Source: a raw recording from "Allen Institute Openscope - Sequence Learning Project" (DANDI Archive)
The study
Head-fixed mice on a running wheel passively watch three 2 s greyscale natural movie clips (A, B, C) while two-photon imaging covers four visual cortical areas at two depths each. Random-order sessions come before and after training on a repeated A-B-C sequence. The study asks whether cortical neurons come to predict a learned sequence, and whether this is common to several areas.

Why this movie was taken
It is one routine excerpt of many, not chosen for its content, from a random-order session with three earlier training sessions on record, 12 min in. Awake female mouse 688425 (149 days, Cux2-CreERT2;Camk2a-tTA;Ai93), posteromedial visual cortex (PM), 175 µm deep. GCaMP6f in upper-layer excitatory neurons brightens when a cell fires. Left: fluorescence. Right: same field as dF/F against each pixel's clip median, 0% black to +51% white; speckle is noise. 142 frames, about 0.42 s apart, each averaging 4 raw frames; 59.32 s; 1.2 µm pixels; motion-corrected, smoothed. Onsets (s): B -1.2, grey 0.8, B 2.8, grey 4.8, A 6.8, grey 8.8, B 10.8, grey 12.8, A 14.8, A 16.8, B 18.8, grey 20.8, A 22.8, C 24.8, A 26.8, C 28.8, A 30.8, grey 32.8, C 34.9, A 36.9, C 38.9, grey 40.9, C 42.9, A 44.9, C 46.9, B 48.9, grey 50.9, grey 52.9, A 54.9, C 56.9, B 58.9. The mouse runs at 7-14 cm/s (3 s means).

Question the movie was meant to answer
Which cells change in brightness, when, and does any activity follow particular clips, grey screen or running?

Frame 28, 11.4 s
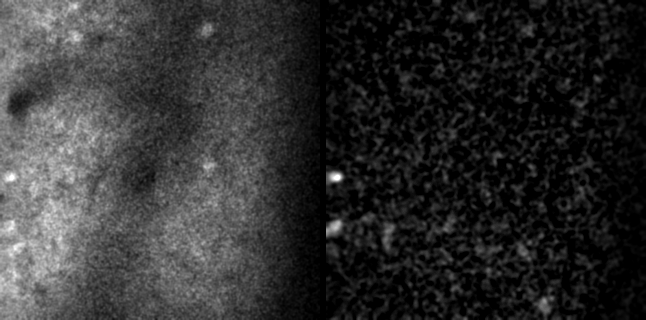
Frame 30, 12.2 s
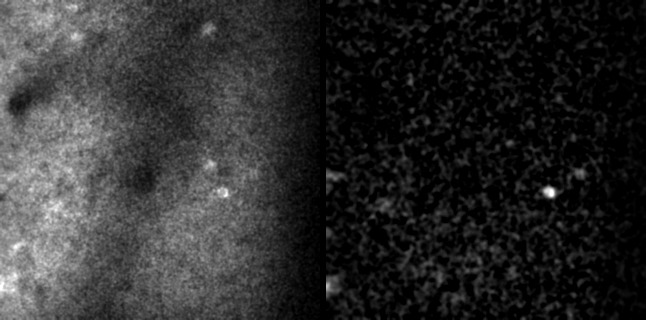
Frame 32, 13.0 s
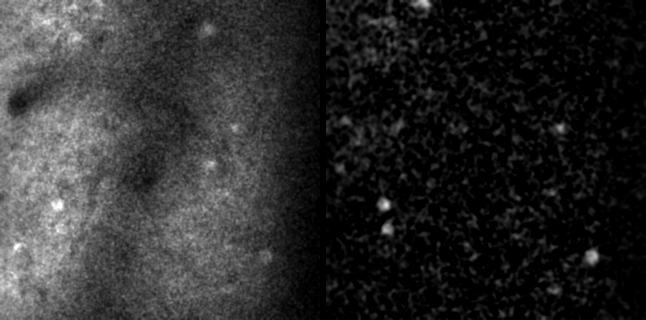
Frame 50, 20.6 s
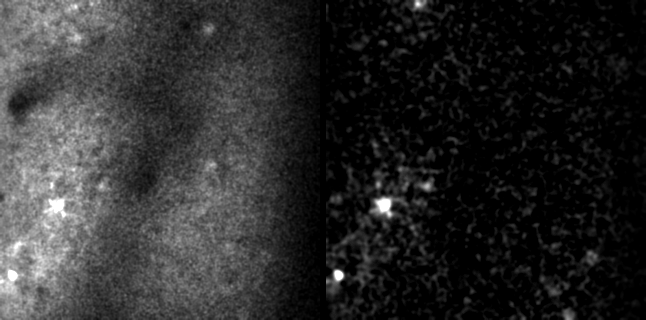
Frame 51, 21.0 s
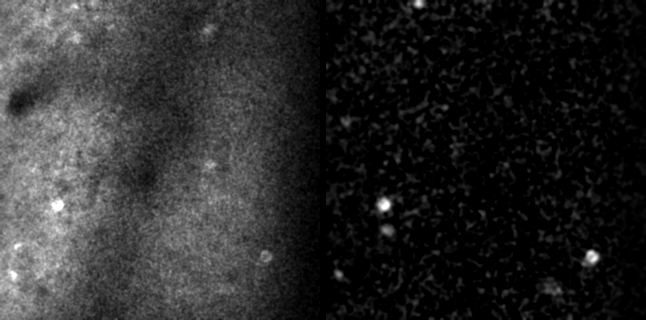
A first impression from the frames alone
A widely spaced group co-fires across different screen changes, often with the right-of-centre cell leading. Frames: the right-of-centre site rises moderately at 13.0 s (0.2 s into grey after B), and the left-of-centre soma saturates one frame later. The notes give the same order at 8.8 then 9.3 s (A to grey) and at 56.8 then 57.2 s (A to C). The lower-middle source joins at 9.3 and 57.2 s. All of these sites are up again at 59.3 s (C to B), although the right-of-centre cell is then weak. The lower-middle site at 57.2 and 59.3 s matches the one that saturated alone at 1.7 s. Inference: because the shared events cross several screen pairs, this group is not explained by scene content. It could be an assembly that answers change, or one that is internally generated. The notes treat these cells mostly one at a time. Exception: the left-of-centre soma fired at 53.4 s without a screen change, and the right-of-centre site was not seen to be up at 53.9 s.

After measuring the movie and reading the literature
Three brain cells co-fire during slow running
Three nerve cells far apart in a mouse's visual cortex lit up together a few times around screen changes, mostly while the mouse ran slowly and often as one film clip ended; this overlap looks best explained by shared slow-running periods plus each cell's own visual preference, and a dedicated group is not shown.

First, what went against the finding. The idea needs three cells to fire together more than slow running and clip preference predict. When transitions are shuffled only within the same speed class and A-end status, none of the three pairs exceeds chance (p 0.60, 0.18, 0.10). Allowing for the trio having been picked, 12% of shuffles hold a triple as tight, and without the last 6 s the trio is unremarkable. The earlier movie alone gives p 0.22, 0.048 and 0.059. Lags at native rate, pupil and the full session cannot be tested here.

What is seen: R, L and M, up to 155 µm apart, are nearly silent from 15 to 53 s and overlap at 8.8-9.3 s and 57.2 s; R and L also at 13.0-13.5 s; at 59.3 s R is only fading. Positions repeat and the image barely moves. The 8.8 s event is selective (4 of 41 active sources), but those at 56.9 and 58.9 s recruit 13 and 10. In the same field three days earlier, all three sites are active and overlap fully once, with pairs five more times.

The reader's inference needs correcting. Scene content is not excluded: R answers 5 of 16 A endings and 2 of 44 other transitions, so 'A to grey' and 'A to C' share a scene; L answers 9 of 20 grey onsets. R does not reliably lead: one frame ahead at three events, near tie at one, and L first or alone at several others. Change as such is not enough, as most transitions evoke nothing.

What the cells share is the running state. R is active at 6 of 18 slow and 1 of 42 faster transitions, L at 9 of 18 and 5 of 42; all four slow A endings recruit both. This link is post hoc, from 3 s means, and only suggestive under circular shifts (p 0.13-0.25 in the main movie; 0.02-0.04 for R and L, 0.53 for M in the other). It agrees with falling PM activity during running (PMC8967903).

Averaging four raw frames (0.42 s) could produce the one-frame lead or hide its reverse, display clipping hides true amplitudes, and 59 s excerpts ending mid-event, with slow running in blocks, could produce the apparent grouping; dF/F against the clip median could not, since the fluorescence shows the same rises.

I conclude that the events are real, that shared state plus individual preference explains them best, and that an assembly is neither shown nor excluded. No paper from this dandiset was found.

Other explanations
1. A true assembly with gain shared beyond running and stimulus. For: shuffles that ignore speed, both movies, p 0.002-0.016; small leftover for R-M and L-M within speed class. Against: R-L leftover absent; selection-corrected p 0.12; last-6-s dependence. About 20%.
2. Scene content alone. R starts 1.7-2.0 s into A or at its end, so 'A to grey' and 'A to C' share a scene, which the first reader missed. Against: R skips 11 of 16 A endings. About 10%.
3. Pure change detector. Against: R, L and M are silent at most of 60 transitions, and L (53.4, 49.2, 50.9 s) and M (51 s) fire near grey-to-grey boundaries. Below 5%.
4. Fixed R-to-L sequence. One frame ahead at 8.8, 13.0, 10.5 s; near tie at 56.8 s; L up before R at 32.8 s; each fires without the other elsewhere. Below 5%; R preferring clip end and L the next screen would give the usual order.
5. Motion, focus or display. Against: shifts 0.3 px or less in both movies, stable cell-sized peaks. But whole-field brightness rises 2.0-2.6 SD at 57.2-58.1 s (and up to 3.0 SD at 29.5 s in the other movie), so global activity or small z-motion may add there. About 3%.

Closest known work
Nearest: PMC8967903 (opened in passages): running is often associated with lower activity in PM and AM, in an Allen dataset that includes Cux2 mice. Same area and sign; differs in being population tuning. Left as new: only an example of three cells whose clip-boundary responses appear at slow running.
PMC8376248 (opened in passages): layer 2/3 ensembles in awake mouse visual cortex lasting up to 46 days. Similar idea; here an ensemble is not established.
PMC7012453 (opened in passages): coactive groups explain V1 single-trial variability better than stimulus or running. It uses the control that matters here (correlation after removing stimulus and running).
PMC8397750 (opened in passages): V1 responses to natural movies are sparse episodes of fixed timing and variable gain, as R at the end of A.
PMC10849505 (search opening only): omission activity in V1; lead only. PMC8356785 could not be opened.

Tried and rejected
Shared gain beyond speed and A-end (came out against it for all three pairs, p 0.10-0.60). Trio tighter than chance after selection (p 0.12; fails without the last 6 s). Replication in the earlier movie alone (p 0.22, 0.048, 0.059). Strict R lead. General change response. Different cells or motion (rejected). Cross-transition pairs as a rare class (main movie has 5, shuffles about 20). Field-wide correlation structure is kept across days (r 0.74), but shared clip tuning could produce that. Cannot be run here: native frame rate, pupil, full session, finer speed.

